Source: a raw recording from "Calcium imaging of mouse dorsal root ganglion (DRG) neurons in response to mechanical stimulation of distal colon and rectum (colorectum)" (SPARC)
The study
The authors record calcium responses of dorsal root ganglion (DRG) neurons, in ganglia still connected to the colorectum ex vivo, to mechanical stimuli (distension, mucosal shear) and then to chemical stimuli (acidic hypertonic solution, inflammatory soup), and map where responding neurons lie in thoracolumbar and lumbosacral ganglia.

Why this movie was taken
It is one of many recordings in that survey, not chosen for what it shows. It films the L6 DRG of a male mouse (23.8 weeks, saline group) in widefield. VGLUT2 sensory neurons express GCaMP6f (brighter when calcium rises); only a small share serve the colon. The stimulus, read from the file name, is probably graded distension (steps from 15 to 60 mmHg); onset times are not recorded. Top: fluorescence as deposited, reduced in size. Bottom: same field, aligned, each spot's rise over its baseline relative to its surroundings (black none, white 4%), lightly smoothed in space and time; it hides field-wide changes, and focus shifts, movement or debris can light it up. Rings or crescents there during shifts are probably dust. 177 frames, one in 11 of 1947, so brief events can be missed; no time stamps (complete recordings in this series last about 30 to 35 s) and no scale.

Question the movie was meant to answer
Do any neurons in this ganglion change calcium during the recording, and if so which, when and for how long?

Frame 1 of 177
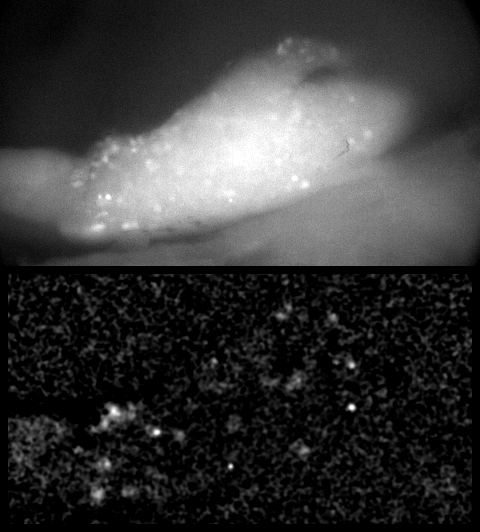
This L6 dorsal root ganglion holds the cell bodies of sensory neurons whose axons run out to the periphery and inward to the spinal cord. Glutamatergic (VGLUT2) neurons carry GCaMP6f, and only a few of them serve the colon. When the gut wall stretches, mechanosensitive endings there can fire; spikes that invade the soma open voltage-gated calcium channels, and the indicator brightens in fractions of a second, then fades as calcium is cleared. Graded distension, the probable stimulus, would test which neurons respond and at what pressure.

At the outset, many somata are resolved as bright dots, crowded at one tapered end beside a nerve trunk and scattered elsewhere over a diffuse glow from deeper, out-of-focus cells and fibres. Resting brightness mixes indicator expression, depth and calcium, so a bright cell is not necessarily an active one.

Several compact spots already sit above their own baseline, including one near the dark thread at the opposite end and a patch in the crowded end. They could be neurons with ongoing activity, but so many at once, often over bright somata, could equally reflect early bleaching or a slight focus difference. One frame cannot separate these, and no evoked response can be claimed yet.

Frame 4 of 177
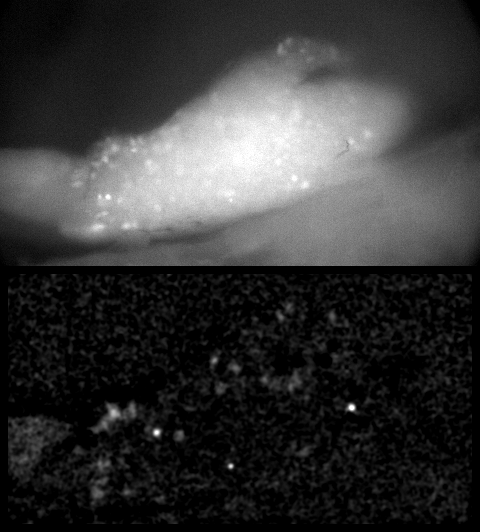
No cell begins a clear calcium response in this interval, roughly half a second if the recording lasts as long as others in the series. The ganglion is mostly settling from the state it started in. Signal fades in a soma on the far side of the dark thread, in the pair of bright somata near the lower border, and in several cells of the crowded end. Calcium being cleared after earlier spikes could do this, but so many scattered cells declining together fits a shared cause better, such as early bleaching or a small focus change.

Three compact spots behave differently and hold their level: one beside the thread, one just inside the crowded end, and a very small one near the lower border. Steady firing could keep calcium raised there, though the thread could shift over its neighbour, and a stable offset from baseline is not yet evidence of activity. Two faint spots near the upper border remain too weak to call.

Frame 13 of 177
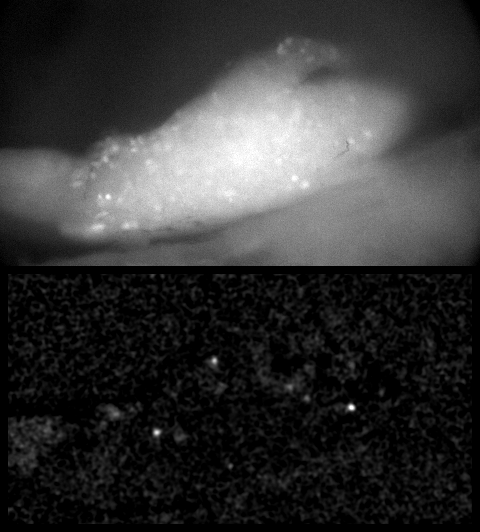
Individual cells now begin to separate from the shared settling. Over roughly 1.5 to 2 seconds, if the recording has the series' usual length, the very small spot near the lower border stays bright at first, then fades almost to background, and its dot also dims in the raw fluorescence. That late, separate decline would fit a neuron that stopped firing and is clearing calcium, though its onset was not recorded and a small particle moving out of focus could look the same.

At the upper margin, a spot that was faint brightens over the first half of the interval and then stays up while its neighbour fades. A neuron starting to fire is plausible, but a slight shift at the tissue edge could also raise it, so it is only a candidate.

The spots beside the thread and inside the crowded end still hold. The diffuse patch among the crowded somata keeps sinking, which again suggests bleaching or focus drift. None of this can be tied to distension.

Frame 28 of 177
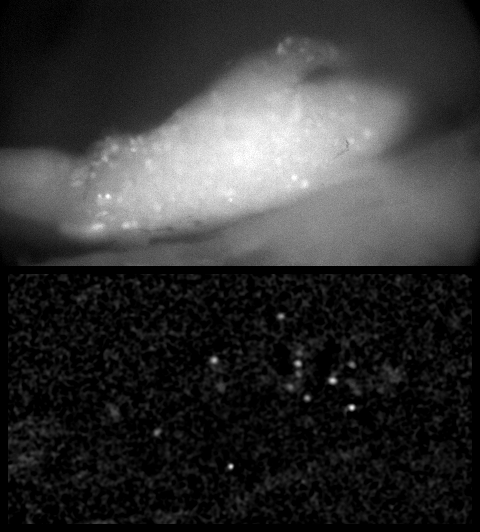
Several neurons in the half of the ganglion toward the thread brighten almost together at the end of this interval, most likely the first answer to the stimulus. At least four compact, soma-sized spots, one in the small upper lobe, are near background until about frame 25 and then rise within about half a second, assuming the usual recording length. Two of these somata gain 6 to 7% over their surroundings in the raw fluorescence, as spikes loading them with calcium would produce.

The whole ganglion starts to shift at the same moment, by about a tenth of a soma's width, as tissue would if the attached colon began to fill. In a shear recording of this ganglion, neurons also brighten from frames 25 to 26, so this is probably when stimuli are switched on. A focus change explains the signal poorly, because the bright resting soma beside the thread and the resting pair near the lower border keep their contrast within about 1%.

The small spot near the lower border brightens again early and stays bright. Its earlier fade was therefore a dip, fitting renewed firing or a particle returning to focus. The crowded-end spot fades gradually, while those beside the thread and at the upper margin persist.

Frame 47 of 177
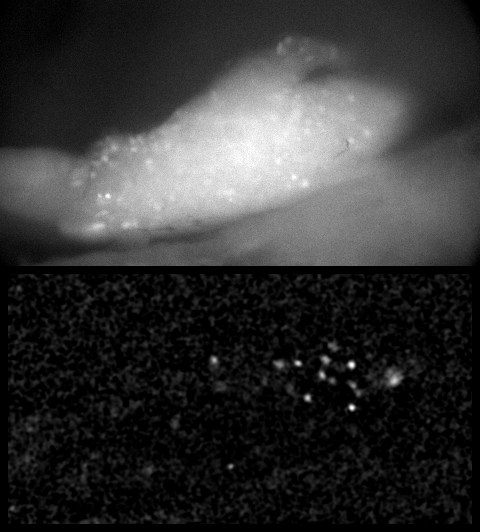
Neurons toward the thread follow separate time courses while the stimulus is probably being held, over roughly 3 to 3.5 seconds at the usual recording length. The upper-lobe cell fades to near background, and a central cell that rose first loses about a third of its gain within a second, as expected of an afferent that adapts to steady stretch. One neuron rises early and then partly falls, while another across the thread rises and stays high, fitting sustained firing. Others join later, including three neighbours in succession near the end, so the first volley was the start of a staggered series.

The ganglion's shift is complete within the first second and its position then holds steady, so movement cannot explain cells that rise one or two seconds later. Different thresholds, or calcium from slow spike trains adding up, probably can. In other recordings of colorectal DRG somata, transients begin to sum above about 0.5 spikes per second (PMC6513768). The broad patch at the ganglion's far margin rises too, and could be out-of-focus cells or a moving edge.

Elsewhere, one cell toward the crowded end brightens by about 5% and fades, and the small lower-border spot dims again late.

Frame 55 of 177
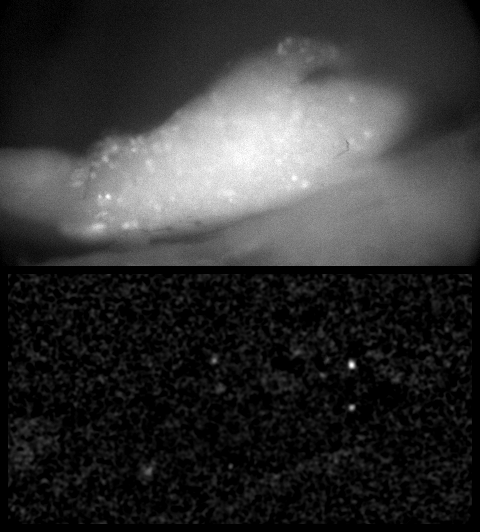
Most of the active group toward the thread falls to near background together, probably because the first distension step is released. Several cells weaken first, then almost all drop within about half a second, in an interval of roughly 1.5 s at the usual recording length. The ganglion moves back toward its resting position at the same moment, about 26 frames after it first shifted. That is close to 5 s, the length of each pressure step in this preparation (PMC6513768). Firing would stop when the wall relaxes, and GCaMP6f in these somata usually returns to baseline within 1 to 2 s (PMC6513768).

The cells began at different times but stop together, as expected if thresholds or spike rates set each onset and a common release sets the end. Bright resting somata nearby keep their contrast, so a loss of focus is unlikely. The diffuse marginal patch disappears with the group and may be deeper responding cells or an edge effect.

One neuron farther from the thread stays bright in the raw fluorescence, so it probably keeps firing after release. The spot beside the thread dims early, then partly recovers. Toward the crowded end, one faint spot strengthens slightly, while the small lower-border spot nearly fades again.

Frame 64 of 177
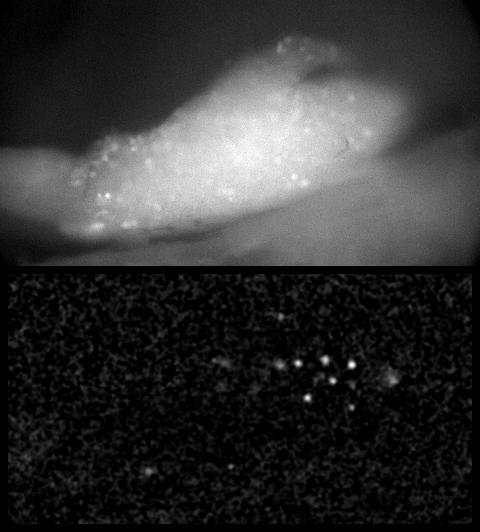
The group of neurons toward the thread brightens again as a set, probably at the start of a second distension step. After about a second near background, at least five soma-sized spots, one faint in the upper lobe, reappear together and strengthen within roughly half a second, at the recording's usual length. The ganglion shifts again from about frame 60, 35 frames after its first shift, and the neurons follow within a few frames. Many of the same cells therefore answer a second, matching event, as mechanosensitive afferents should when the wall is stretched again.

The tissue movement is real but small, about a tenth of a soma's width, and the bright resting soma beside the thread does not change contrast with it. So the cells' gain is better read as calcium entry than as focus. Faint patches over the nerve trunk and adjoining tissue fade, and the diffuse marginal patch returns. These broad changes may be out-of-focus light altered by the movement, though the marginal patch could also hold deeper responding cells.

The neuron that stayed bright through the quiet gap dips only slightly and recovers, so it remains a good candidate for sustained firing. The spot beside the thread dims as its neighbours rise.

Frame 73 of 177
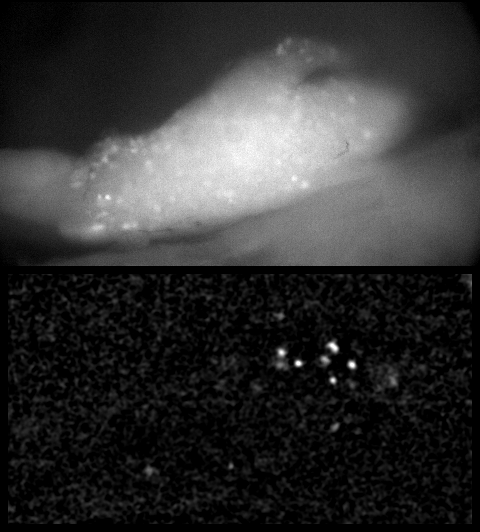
Neurons toward the thread now differ in how they answer the second step: over about 1.5 to 2 seconds, at the usual recording length, some join while another drops out. Near the cleft below the upper lobe, two touching spots brighten within about a second to nearly three times their gain in the first step. A third soma, toward the ganglion's middle, rises more gradually by about 7% after showing nothing in the first step. If pressure rises from step to step, that soma behaves like a higher-threshold afferent. Meanwhile the cell nearest the lower side of the group fades steadily to background while the step is probably still held, fitting adaptation, and two neighbours stay bright throughout.

The ganglion's position barely changes during these exchanges, and the bright resting soma beside the thread keeps its contrast. Movement therefore explains opposite changes among close neighbours poorly.

The spot beside the thread fades almost away and a faint one emerges by its other end. The thread itself keeps its place on the tissue, so it is not simply covering and uncovering a soma. A neuron that stops firing is possible, but the spot's course does not match the steps.

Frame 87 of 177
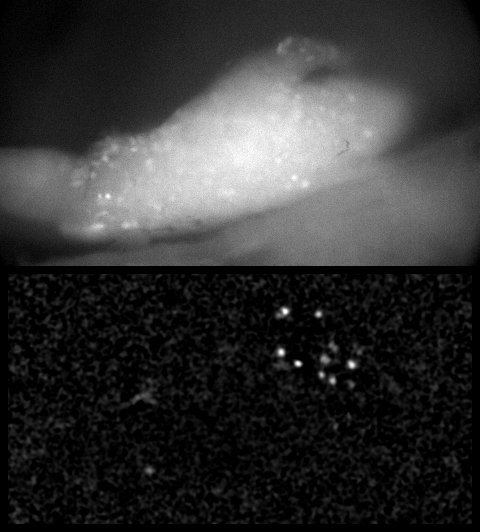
Neurons toward the thread keep exchanging places as the active set while the second step is probably held, over roughly 2.5 seconds at the usual recording length. The touching pair by the cleft stays bright for more than a second, then fades, as an adapting afferent's calcium would when its firing slows. A small neighbour appears beside the weakening cell below. Three somata stay bright throughout, two toward the ganglion's middle and one nearer the thread, fitting sustained firing. The tissue holds its position through most of this, so these differences probably belong to the cells.

In the upper lobe, one soma already bright at rest climbs gradually by about 10% over its surroundings, and a second, after weak flickering, brightens only in the last two frames. That second rise comes just as the dimmed light around the ganglion abruptly recovers, which probably marks release of the step. It may therefore be a response to release, or the lobe settling.

The diffuse marginal patch fades while the cells stay up, so it does not follow them rigidly. The small lower-border spot disappears. A faint streak at the crowded end is elongated rather than soma-shaped, so probably a tissue edge.

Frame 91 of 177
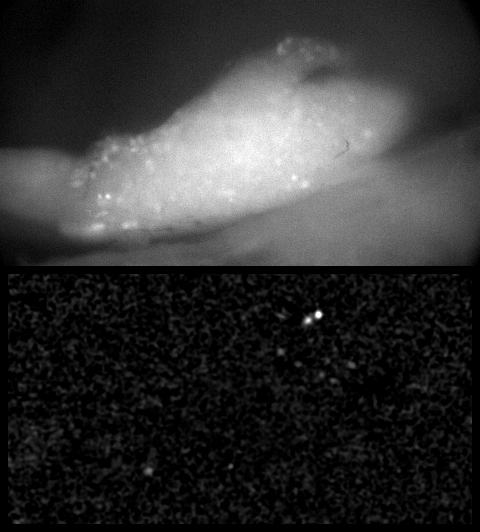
Neurons toward the thread lose their signal together, probably because the second distension step has just been released, while two cells in the upper lobe gain it. Over about 0.7 s at the usual recording length, every bright soma in the main group fades steadily to a weak trace, including the three that had stayed up. The fades run in parallel because one event, relaxation of the wall, would stop all their firing at once, and the remaining calcium is then cleared at similar rates. The release comes about 26 frames after the step began, matching the first one. The bright resting soma beside the thread does not soften, which argues against a local loss of focus.

In the lobe, the soma that began rising at release gains about 14% over its resting level, and an adjoining one follows about 0.3 s later, while the one that had climbed earlier fades. These two rise when the main group falls, so they could be afferents driven by the relaxing wall or neurons firing on their own. A small movement of the lobe remains possible for them.

The small lower-border spot returns faintly.

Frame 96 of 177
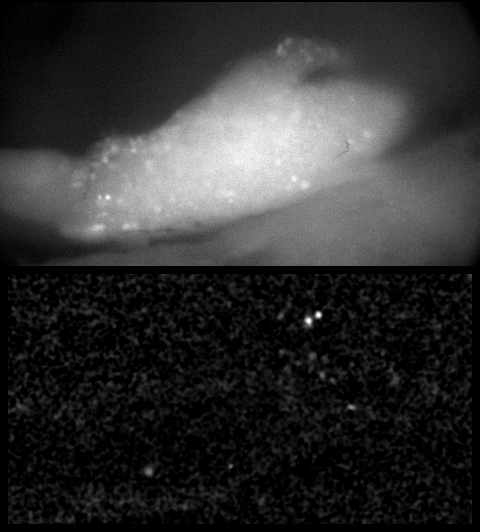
Two upper-lobe neurons keep their signal in the pause between steps, while the main group toward the thread sits near background. Over roughly 0.9 s at the usual recording length, the group's last traces vanish as calcium is cleared, and a few faint somata return only at the end. The lobe pair stays bright throughout, but the balance shifts: the cell that joined second strengthens as the first begins to dim. Separate firing would do this, with calcium entry outpacing clearance in one soma and lagging in the other. A small tilt of the lobe could also trade brightness between them, although the lobe shifts with the rest of the ganglion.

At the last frame, light around the ganglion dims abruptly and the tissue shifts, about 35 frames after the second step began, so a third step has probably just started and the group's faint return is its first sign.

The spot beside the thread climbs through the whole pause while the thread keeps its place, so its change is not explained by the thread and does not follow the steps. One soma toward the crowded end holds a modest signal and the small lower-border spot stays faint. These could reflect low ongoing activity or steady offsets.

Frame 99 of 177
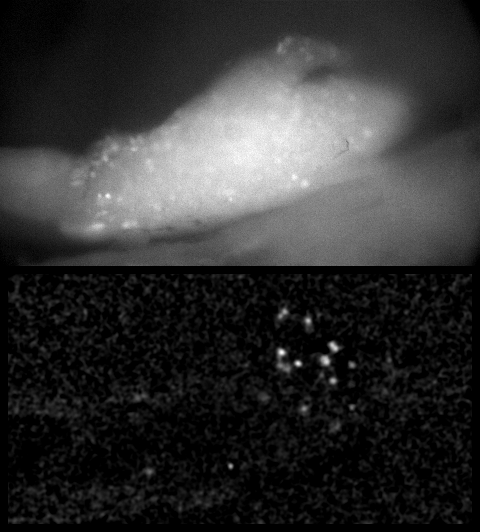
Neurons of the main group toward the thread brighten together at the onset of what is probably the third distension step, while the upper-lobe pair loses signal. Over about 0.5 s, at the usual recording length, at least six soma-sized spots below the cleft rise from faint or absent, mostly in the first 0.2 to 0.4 s. A shared volley of spikes could load these somata with calcium that fast, and this is the third time that the same region answers a shift of the ganglion. The onsets are evenly spaced, about 35 frames apart, as expected of a programmed stimulus.

In the lobe, one of the pair almost vanishes and the other dims more slowly, while two touching spots appear on its opposite side. The lobe pair thus brightened at release and fades at onset, the reverse of the main group. That fits neurons silenced or unloaded by distension, but two cells and one cycle are too few to decide, and a local lobe movement would look similar.

A wedge-shaped patch, too irregular for a soma, flares and fades along the crowded end's upper margin, where the tissue edge meets the dimmed surroundings.

The small lower-border spot strengthens as the crowded-end soma dims, so neither looks like a fixed offset.

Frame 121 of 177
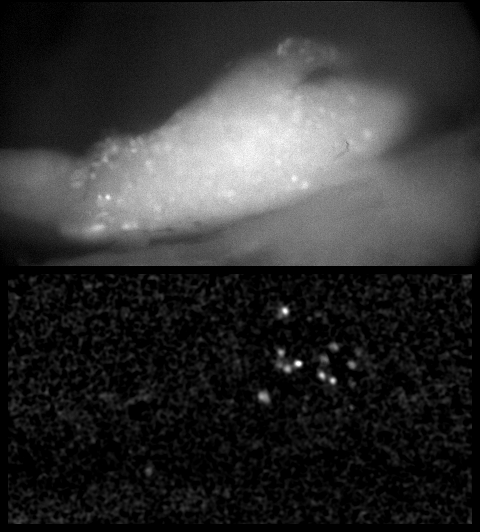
Neurons of the main group toward the thread stay elevated through the third step, for about 4 s at the usual recording length, but their levels diverge. One soma near the cleft stays bright throughout, fitting sustained firing. Toward the ganglion's middle, two somata that were silent in the first two steps climb gradually by about 3%, as calcium would if spikes arrived slightly faster than it is cleared. If pressure rises with each step, these would be late-recruited, higher-threshold afferents. In the group nearer the thread, one soma fades over the first half while the cell beside it emerges, and another rises early and weakens at the end. Separate firing and adaptation explain this better than tissue sliding, because the ganglion's true position hardly changes during the step.

The upper-lobe cells sink early, then one brightens abruptly at the end, while much of the main group is still up. It is not simply a mirror of the main group.

The spot beside the thread, bright for most of the interval, fades at that same moment, but the thread has not moved over it, so its cause stays open. The small lower-border spot disappears early, along with its raw dot.

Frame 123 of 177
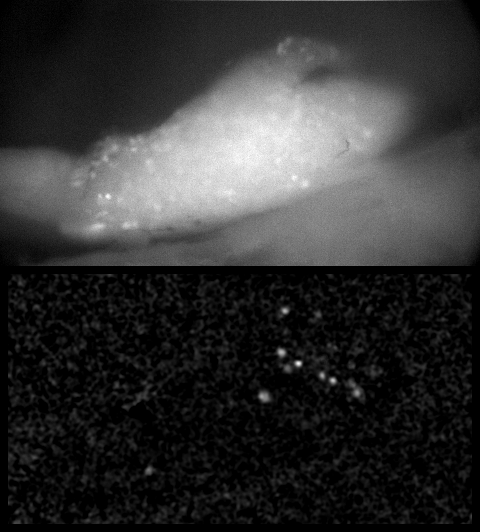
Neurons nearest the ganglion's outer end lose signal together over about 0.4 s, at the usual recording length, while those toward the middle mostly keep theirs for now. The third distension step has probably just been released: the tissue returns toward rest and the light around the ganglion recovers within one frame, about 26 frames after onset, as in the two steps before. Three weaker somata sink toward background in step, as expected when firing stops in cells holding little calcium. Brighter somata would take longer, since more calcium must be cleared. The upper-lobe cell, which had just brightened abruptly, is already dimming, so a brief firing episode is possible there.

The bright resting soma beside the thread keeps its contrast, so focus is not the likelier cause. A thin streak unlike a soma strengthens along the upper margin of the crowded end and is probably a tissue edge. The spots beside the thread brighten slightly, though the thread itself has not moved.

The cell near the cleft dims only slightly and the one toward the middle holds, either because they are still firing or because their calcium is clearing more slowly.

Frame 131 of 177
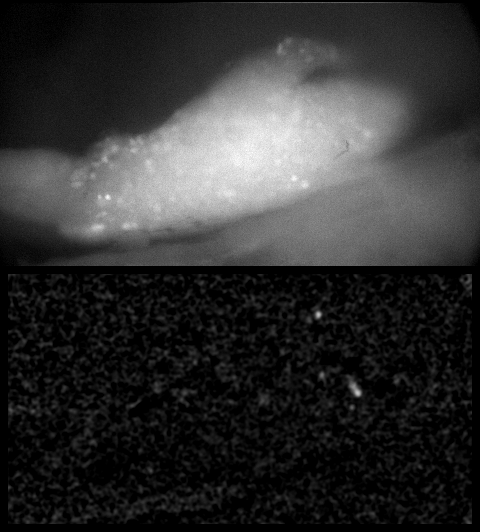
The neurons toward the thread lose their signal as a group after release of the third step, in a sequence lasting about 1.5 s at the usual recording length. The cell toward the middle and the one near the cleft drop most steeply together, and two cells closer to the thread fade more gradually. The pace fits calcium clearance, since GCaMP6f in these somata usually returns to baseline within 1 to 2 s (PMC6513768). This is the third collective fall to follow a release, and resting somata nearby do not blur with it, so an end of stimulus-driven firing is the best reading. The cells that looked sustained were sustained only while the stimulus probably lasted.

In the upper lobe, the cell that brightened abruptly fades, and the neighbour that had been bright in the previous pause returns more weakly at the end. It has now brightened in two successive pauses, which favours activity tied to release or suppressed by distension, though tilt is not excluded.

Beside the thread, two touching spots brighten into a short streak. The thread stays fixed on the tissue, so the streak is not the thread shifting, but whether it is one or two somata is unclear.

The soma toward the crowded end also fades.

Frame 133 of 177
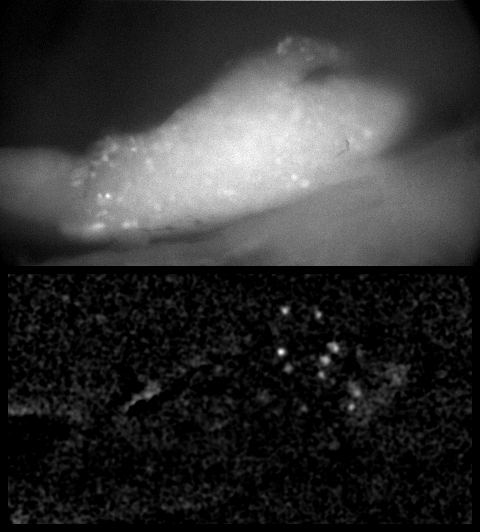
Neurons of the main group toward the thread brighten together again as a fourth distension step probably begins, about 35 frames after the third. Within about 0.4 s, at the usual recording length, at least five soma-sized spots between the ganglion's middle and the cleft strengthen from faint or absent. The one farthest toward the middle becomes brightest, and two near the cleft catch up in the second half. A shared volley could load calcium that fast. The set is not the same as before: the soma across the thread, a bright cell nearer the middle and the central cell, which answered all three earlier steps, have not risen.

Tissue without resolved somata also changes: the streak on the crowded end's upper margin widens beside a dark shadow, a bright and dark boundary appears along the nerve trunk, and the diffuse marginal patch returns. The light around the ganglion drops by about a tenth at this onset, which would redraw such edges. The crowded end, middle, lobe and outer end all move together, so the ganglion is displaced as a whole rather than flexing, and that displacement is far too small to create the somatic signals.

In the upper lobe, a second cell emerges as the first dims a little.

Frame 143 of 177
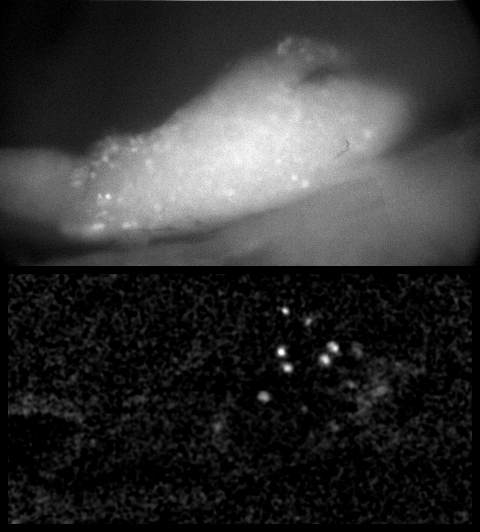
Neurons of the main group toward the thread mostly hold their rise through the first part of the fourth step, for about 1.8 s at the usual recording length, while two more join slowly. The pair near the cleft strengthens within the first 0.4 s and then stays up, with the cell farther toward the middle bright throughout. Below that cell, one soma climbs mainly in the second half, and another, deeper in the ganglion's middle, builds from a faint trace to a clear spot. Both joined only in the third step before, so they again behave like late-recruited neurons, with calcium entry slightly ahead of clearance giving the slow climb.

The streak on the crowded end's upper margin vanishes within about 0.4 s without taking these neurons with it, so the edge effect and the somatic signals are separate. Resting somata keep their contrast, which also argues against a lasting focus offset. One soma below the cleft pair drops out early, probably by adapting, and the spots beside the thread fade. The diffuse marginal patch changes shape and remains ambiguous.

In the upper lobe one cell stays bright, while its partner fades and a different spot appears between them, which separate neurons or a small lobe movement could produce.

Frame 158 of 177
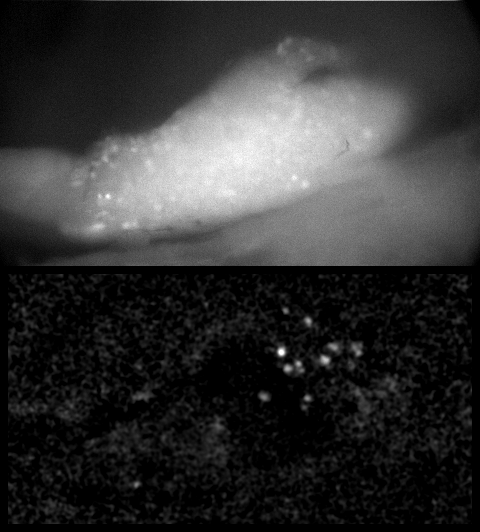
Neurons of the main group toward the thread stay elevated as a set through the rest of the fourth step, roughly 2.7 s at the usual recording length, while individual cells join or weaken. Deeper toward the ganglion's middle, a soma rises from a faint trace within about 1.5 s and then holds, with a smaller neighbour below it, and the outermost cell near the cleft also strengthens. Later recruitment, with calcium entry outpacing clearance, could do this. The brightest cell hardly changes, fitting steady firing. The soma that answered the first three steps but not this one reappears late beside a weakening neighbour, and since the tissue keeps its position the two are probably separate cells.

Away from this group, near the lower border of the crowded end, a single soma-sized spot that had shown nothing before gives a clear transient. It gains about 9% within half a second and decays to baseline in just over a second, with no movement at that time. That fits a short burst of spikes, and it lies well apart from the small lower-border spot followed earlier.

At the very end the light around the ganglion begins to recover and a broad central area darkens, so the step is probably being released.

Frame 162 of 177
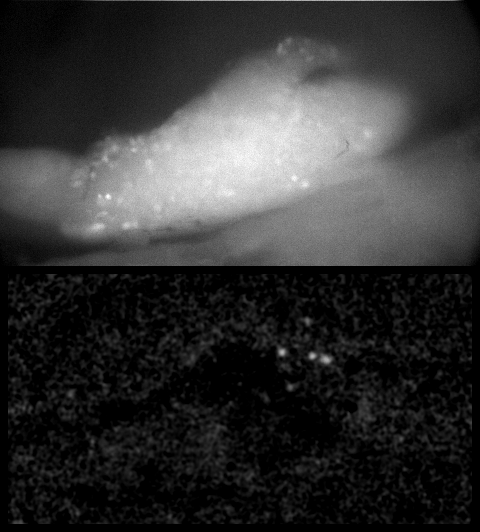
Most neurons of the main group toward the thread lose signal together over about 0.7 s, at the usual recording length, as the fourth distension step is probably released. The outer cells below the cleft fall to a trace in the first 0.4 s, while the two deeper somata that had joined late fade more steadily, and the brightest cell dims last, as the soma with the most calcium to clear would. The tissue drifts back toward rest and the light around the ganglion recovers, about 27 frames after onset. The bright resting soma beside the thread keeps nearly the same contrast, so calcium clearance after firing stops explains the fades better than refocusing.

One cell near the cleft largely keeps its level, and a neighbour absent at first emerges beside it, starting as the others fade. It was darker than its surroundings throughout the fourth step, so the new light belongs to it rather than to its neighbour. Like the lobe cells after the second step, it may fire on release or independently of the stimulus. A fainter spot appears deeper at the end. The upper-lobe cells dim too.

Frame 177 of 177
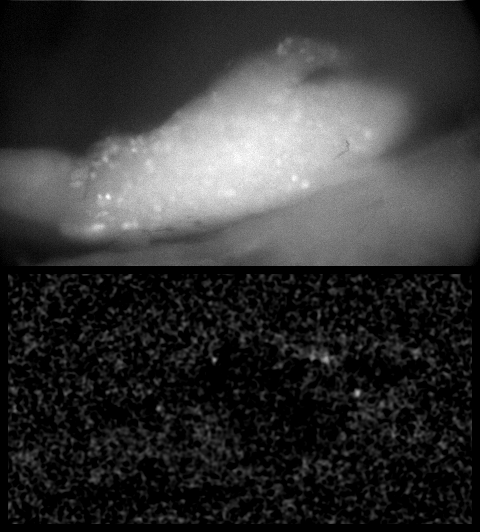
One neuron of the touching pair near the cleft, the one that had just emerged, gives one of the clearest isolated transients of the recording, in the quiet after the last step. It gains about 8% over its surroundings in roughly a second, peaks, then returns to near its starting level over about 1.5 s, at the usual recording length. Its partner, barely two soma widths away, stays nearly flat, so a focus shift is unlikely. A burst of spikes loading this soma, followed by calcium clearance, fits that course. The same position also brightens at the start of shear in another recording of this ganglion, so it is probably an afferent that can be driven, here perhaps by the relaxing wall.

Other neurons in the group and the upper-lobe cell fade early. A spot beside the thread appears late and persists, although the thread keeps its place.

The recording thus ends with a group of probable distension-responsive neurons toward the thread. They rose at four evenly spaced onsets and fell after the releases, while resting somata among them did not change. Which pressure belonged to which step is not recorded.

